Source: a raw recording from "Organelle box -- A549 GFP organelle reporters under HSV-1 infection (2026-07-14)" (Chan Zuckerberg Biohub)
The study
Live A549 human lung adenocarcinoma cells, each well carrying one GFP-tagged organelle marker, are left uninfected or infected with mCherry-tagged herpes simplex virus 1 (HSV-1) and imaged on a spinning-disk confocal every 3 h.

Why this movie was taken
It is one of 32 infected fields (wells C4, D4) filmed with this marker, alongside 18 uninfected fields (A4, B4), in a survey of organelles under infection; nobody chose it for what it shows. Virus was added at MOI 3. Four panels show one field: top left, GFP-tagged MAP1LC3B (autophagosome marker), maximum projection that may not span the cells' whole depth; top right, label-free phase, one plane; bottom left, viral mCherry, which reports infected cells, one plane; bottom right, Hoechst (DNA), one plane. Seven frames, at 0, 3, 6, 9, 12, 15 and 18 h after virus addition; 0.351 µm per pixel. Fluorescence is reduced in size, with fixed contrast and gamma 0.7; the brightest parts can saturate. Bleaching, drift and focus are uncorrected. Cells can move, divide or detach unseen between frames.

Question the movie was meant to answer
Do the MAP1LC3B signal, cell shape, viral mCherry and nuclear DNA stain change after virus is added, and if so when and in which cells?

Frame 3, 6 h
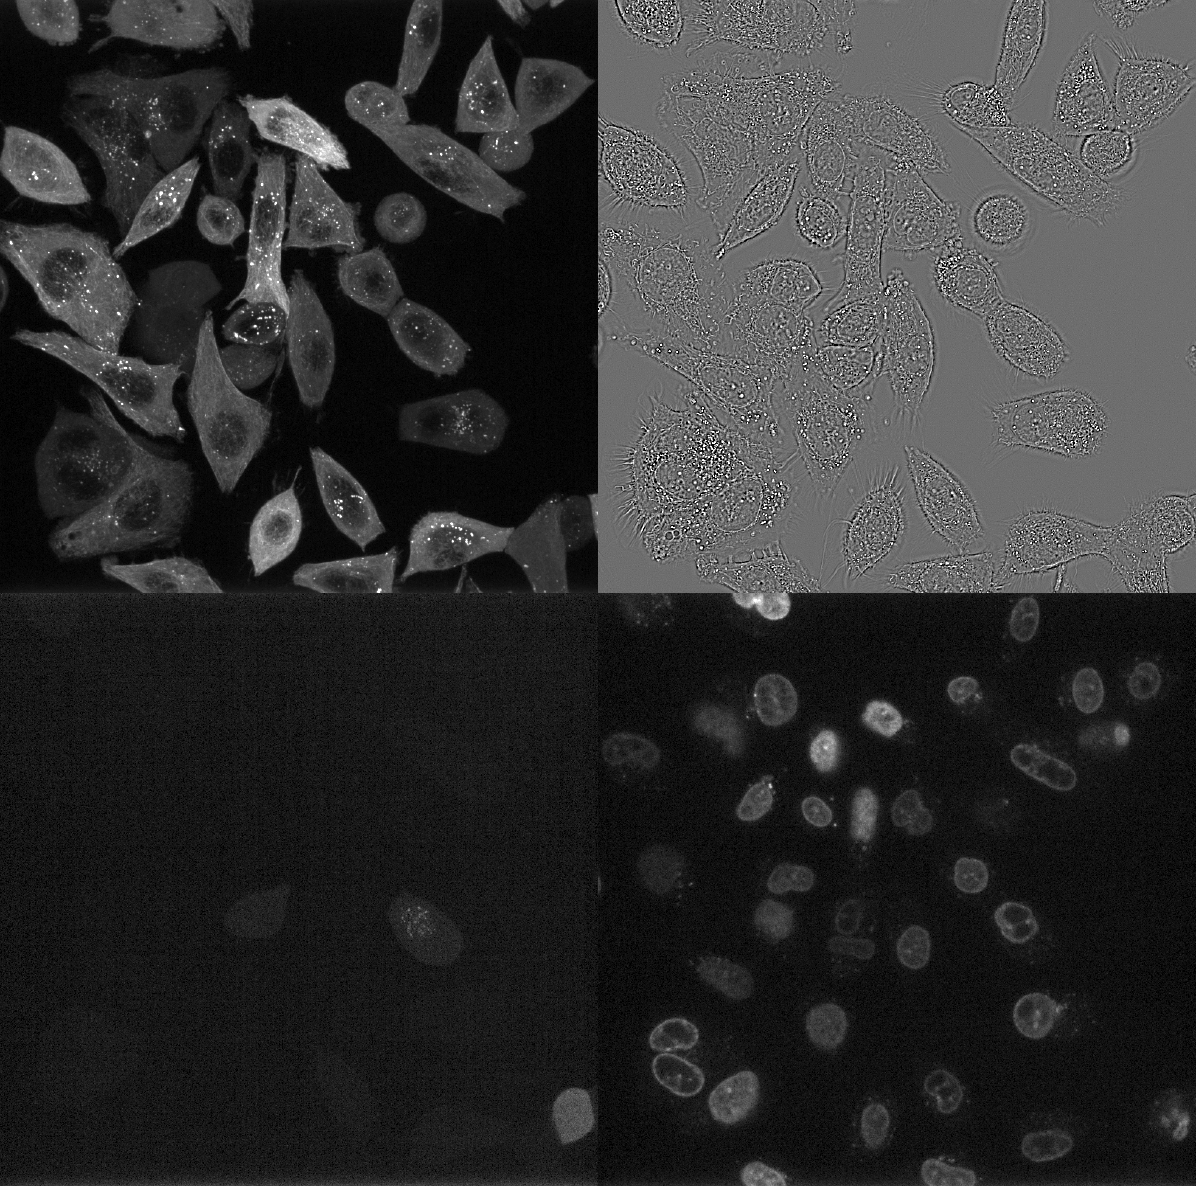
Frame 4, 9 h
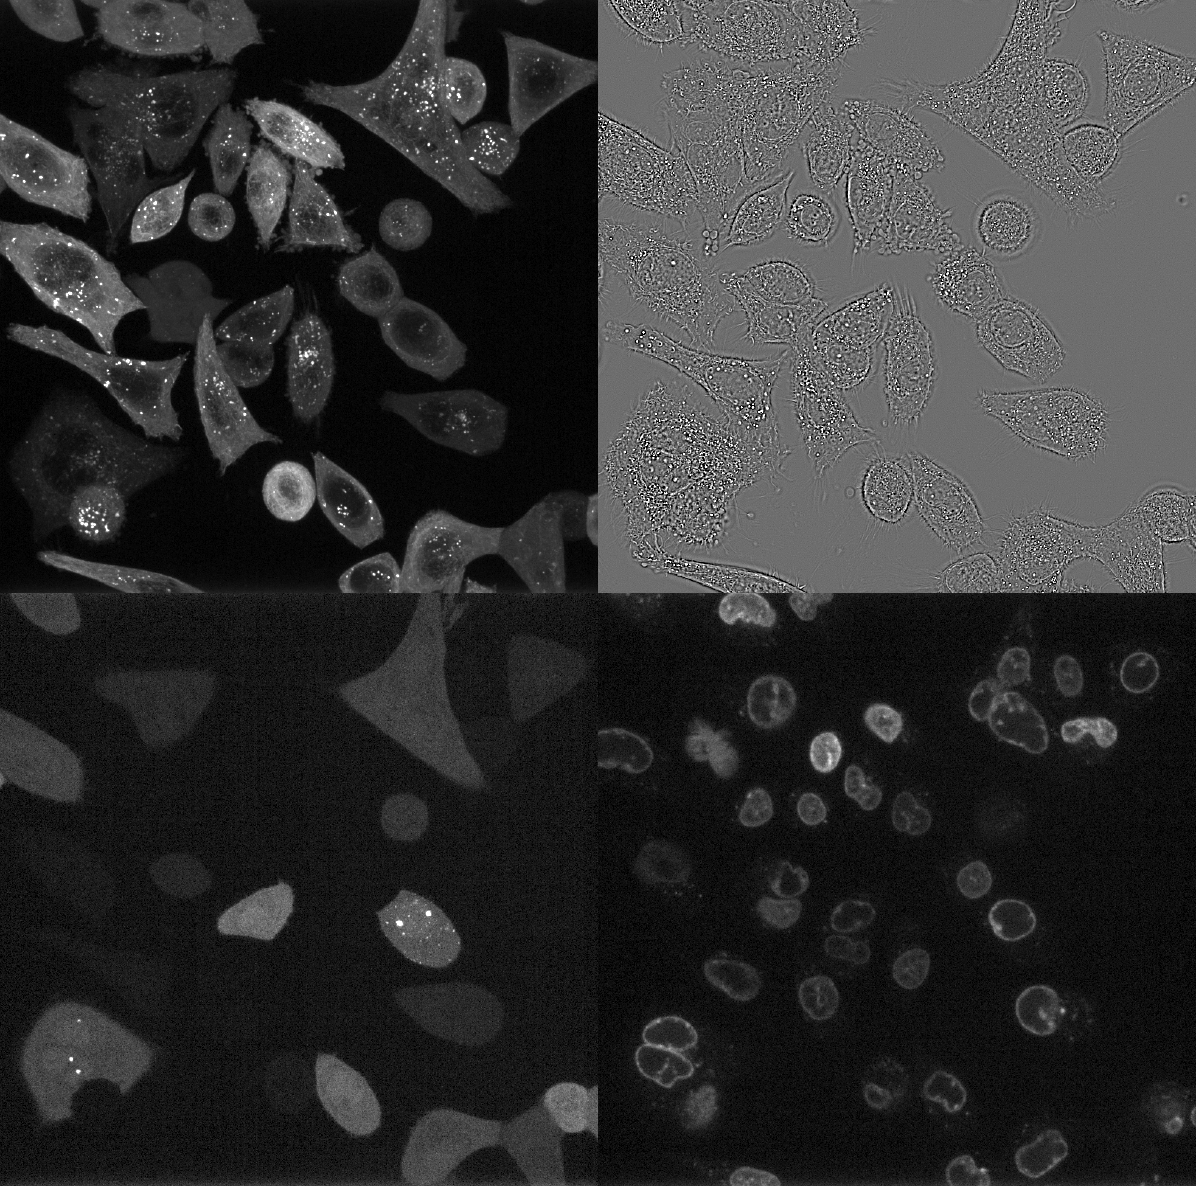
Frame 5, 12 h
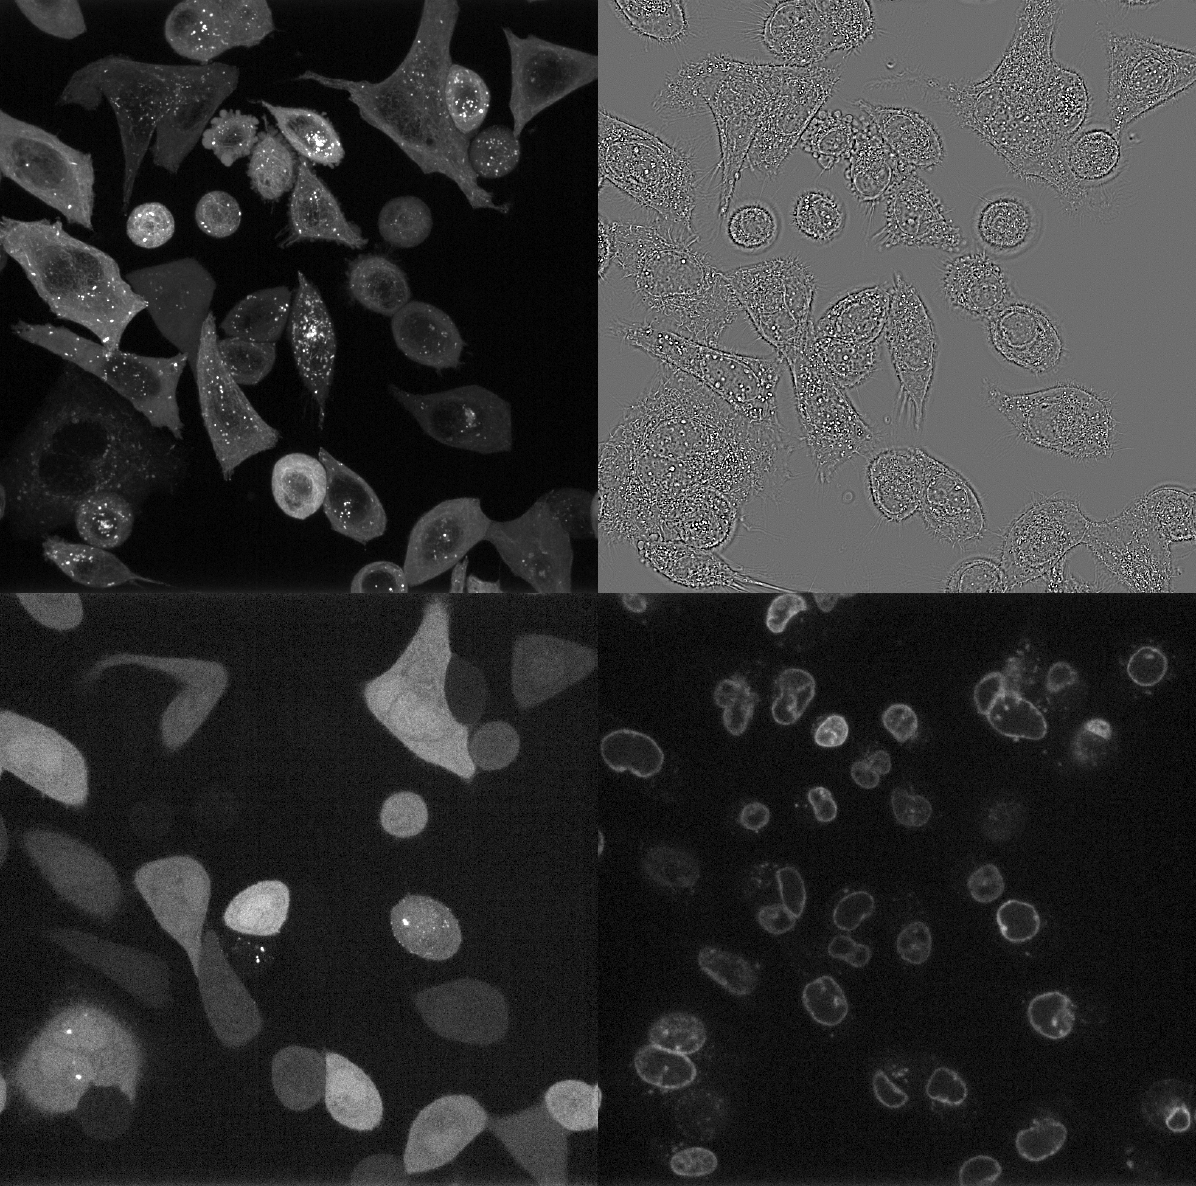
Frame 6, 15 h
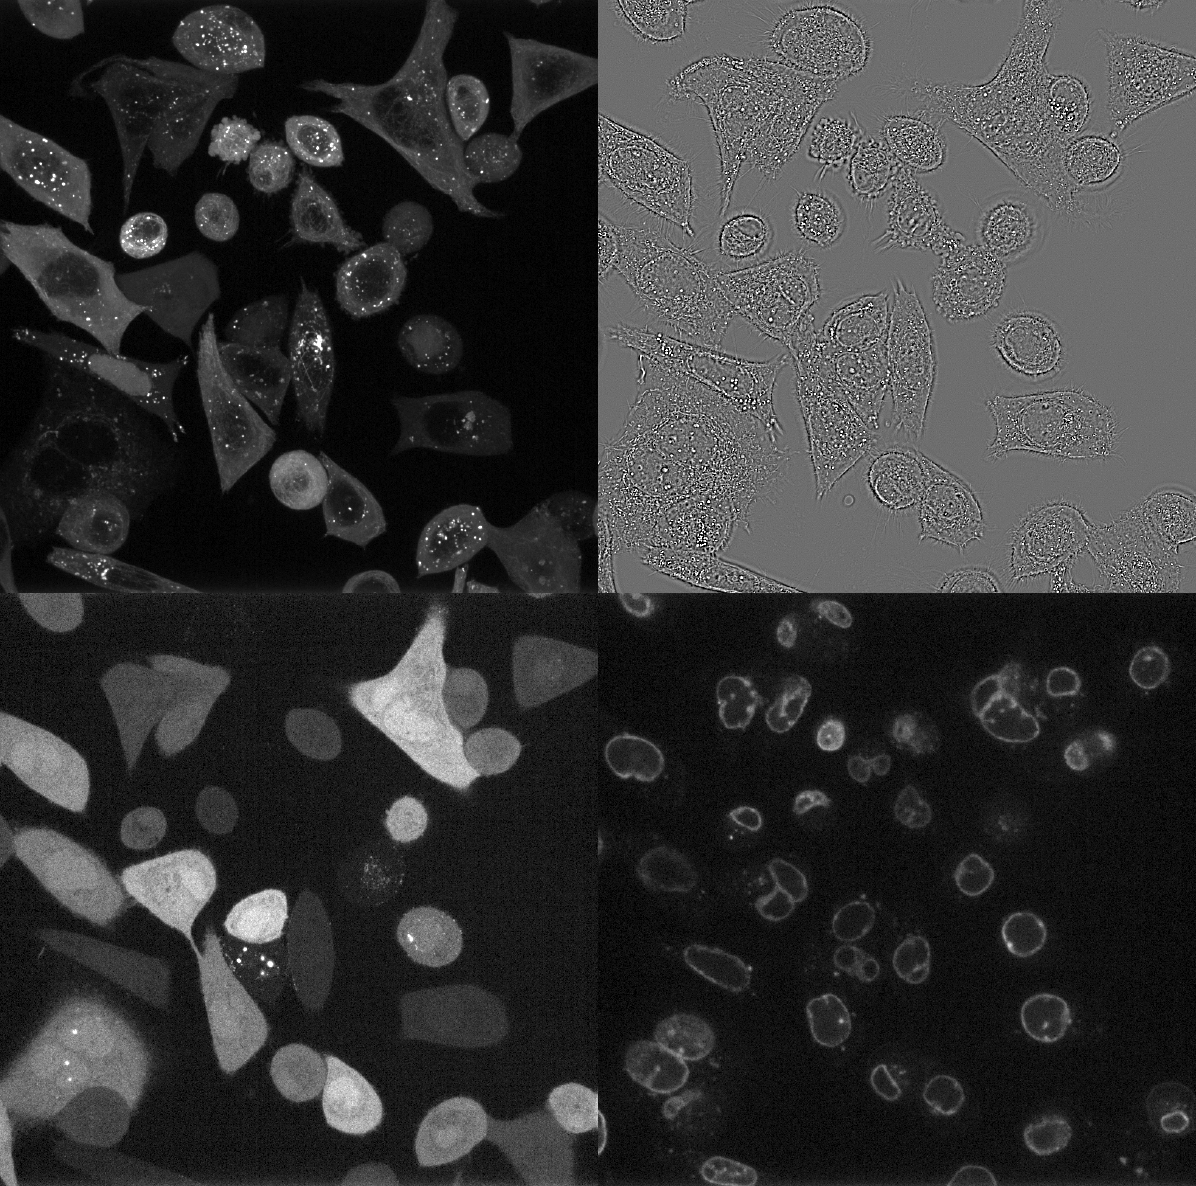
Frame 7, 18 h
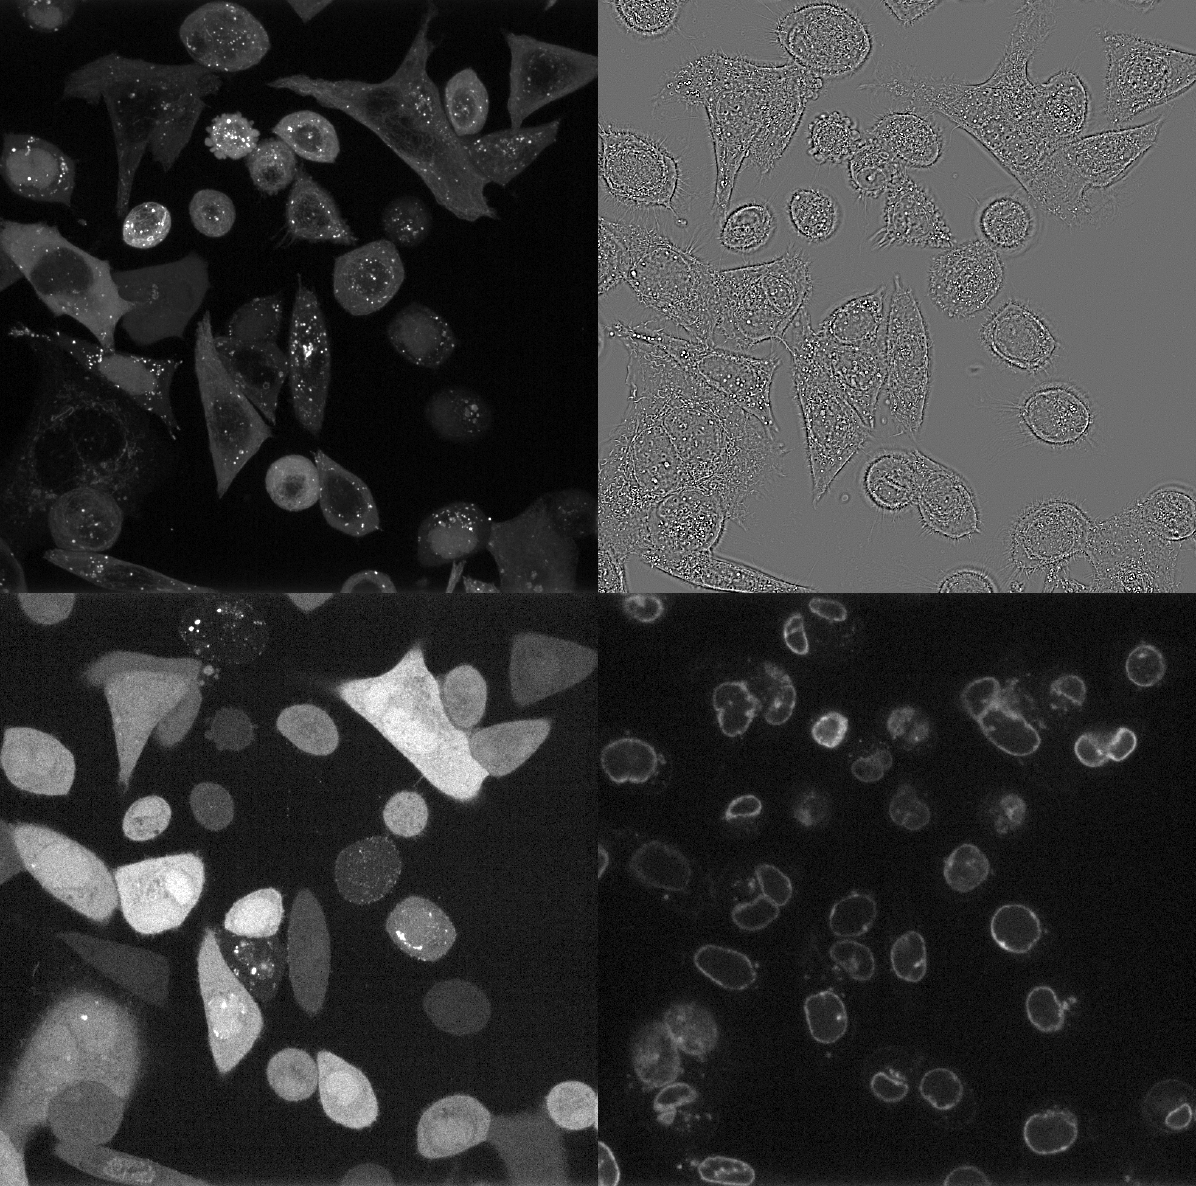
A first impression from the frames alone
LC3B fills the nucleus late in infection while cytoplasm dims. Seen: nuclei that were darker than the cytoplasm at 0 h become filled with LC3B in at least four infected cells, and the cytoplasm dims in the cells where this was followed. Opposite changes in the two compartments argue against simple rounding. Known: soluble LC3 can be nuclear-enriched in other cell lines. Inference: infection changes nuclear transport, retention or nuclear-envelope permeability, or releases LC3B from cytoplasmic structures. The maximum projection still allows some cytoplasm to overlie the nucleus.

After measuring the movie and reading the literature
Autophagy marker LC3B suddenly fills some infected nuclei
In 5 of 147 nuclei counted in the last frames of four herpes-infected movies (4 of the 5 in one movie), the tagged autophagy protein LC3B went, within one or two 3-h frames, from being kept out of the nucleus to filling it, while the diffuse signal around it drained away.

Five clear cells show this, four in the movie where it was noticed, so its tie to infection is suggestive, not established. The tests that would settle the mechanism (z-stacks, free GFP, G120A, bleaching, a barrier reporter) could not be run here.

LC3B normally lies in the cytoplasm of these A549 cells, with dark nuclei (median nucleus/ring 0.43). Late after infection a few cells reverse. In the elongated cell nuclear GFP goes from 16 to 50 and the ring from 35 to 10 between 12 and 15 h. The pair cell reverses then too, and the left-edge and lower-right cells between 15 and 18 h. The field as a whole dims over these intervals, so bleaching cannot raise the nuclei. One cell in an independent infected well does the same through an intermediate frame.

Counted at the last frame, clear cases are 4 of 39, 1 of 26, 0 of 29 and 0 of 53 nuclei: 5 of 147, against 0 of 106 uninfected (p = 0.077). Without the main movie it is 1 of 108 (p = 1.0). Adding one likely and two weak cells gives 8 of 147 (p = 0.022). The control search was completed in a check and found none, though a few uninfected cells are evenly filled at ratio about 1.1.

Could the display make it? GFP is a maximum projection, so overlying cytoplasm matters, but a ring of 7–14 cannot give a nucleus of 20–50. Rounded cells do mislead the automated ratio; the elongated and D4_7 cells stay spread. Hoechst is hollow where GFP is full. mCherry is kept, with a nearly constant ratio in four cells and a rise from 1.55 to 2.46 in the fifth, so the cells have not burst.

Seen: reversal. Inferred: a lost cytoplasmic anchor or weakened nuclear barrier, then retention. EGFP-LC3 is nuclear-enriched in uninfected COS-7 and HeLa, and HSV-1 dilates nuclear pores at similar times. Free GFP is the main open rival. Against simple transfer, total signal roughly halved in the one isolated cell. Against a simple dose effect, 31 mCherry-positive main nuclei did not convert, many brighter.

The nearest paper found no nuclear GFP-LC3 at 6 h in HSV-1-infected HOG cells and attributed nuclear staining to antibodies. What is left as new is a late, live, antibody-free switch in a minority of cells. The record has no paper. First next step: count it in the remaining infected and uninfected fields and look in the archive's 3D stacks.

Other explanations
1. Free or cleaved GFP (about 25%). For: would enter nuclei, and total signal falls. Against: free EGFP is reported evenly distributed; GFP nucleus/ring over mCherry nucleus/ring is 1.7-2.8 in the clear cells. Not excluded: GFP is projected, mCherry is one plane.
2. Binding to viral replication compartments, or altered acetylation/export (about 15%). For: the fill occupies the Hoechst-poor interior. Against: chromatin is marginal hours before the switch. Untested.
3. Rare stress or dying-cell event not specific to virus (about 8%). For: too few cells to show an infection link. Against: none in two controls; mCherry retained.
4. Projection, rounding or focus (about 5%). For: rounded, edge and crowded cells inflate automated ratios. Against: the elongated and D4_7 cells stay spread; ring values of 7-14 cannot sum over a nucleus to 20-50 in a maximum; nuclear GFP rises.
5. Bleed-through (about 2%). Against: Hoechst is hollow where GFP is full; the elongated nucleus has mCherry of only 26, and brighter cells lack the fill.

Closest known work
Nearest: PMC12294389 (opened). HSV-1 with GFP-LC3 in HOG cells: no nuclear GFP-LC3 at 6 h, MOI 40; nuclear LC3B staining judged a polyclonal-antibody artefact; LC3B absent from nuclear fractions. Same virus and reporter type. Different: fixed, early, other cells. Its result speaks against a general early effect but not against a rare late one. Left as new: a live, late (12-18 h), cell-by-cell reversal without antibody.
PMC2843706 (opened): nuclear-enriched, slowly exchanging EGFP-LC3 without virus, so a nuclear LC3 pool is not new.
PMC13622259 (opened): nuclear GFP-LC3 puncta after export block; nuclear LC3 after stretch; no virus.
PMC6584977 (opened): HSV-1 dilates nuclear pores; LC3 not seen in passages read.
PMC5198167 (opened): search terms gave no match. VZV nuclear LC3 puncta are known to me only through PMC12294389.

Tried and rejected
Automatic ratio thresholds are not a frequency: they inflate for rounded, clipped or crowded cells. Correction: the a check gallery stopped before the control candidates; a check filled that gap. Unlabelled review was weak blinding, since I already knew the positives. Whole-cell totals mostly merged neighbours. mCherry level as predictor failed: converted 24-181, unconverted 15-207. Dim evenly filled uninfected cells exist (ratio about 1.1) and a similar one in main at 0 h; these lack an emptied cytoplasm but show that nuclear GFP near parity needs no virus. Hours are not given for six-frame movies because the missing time is unknown.

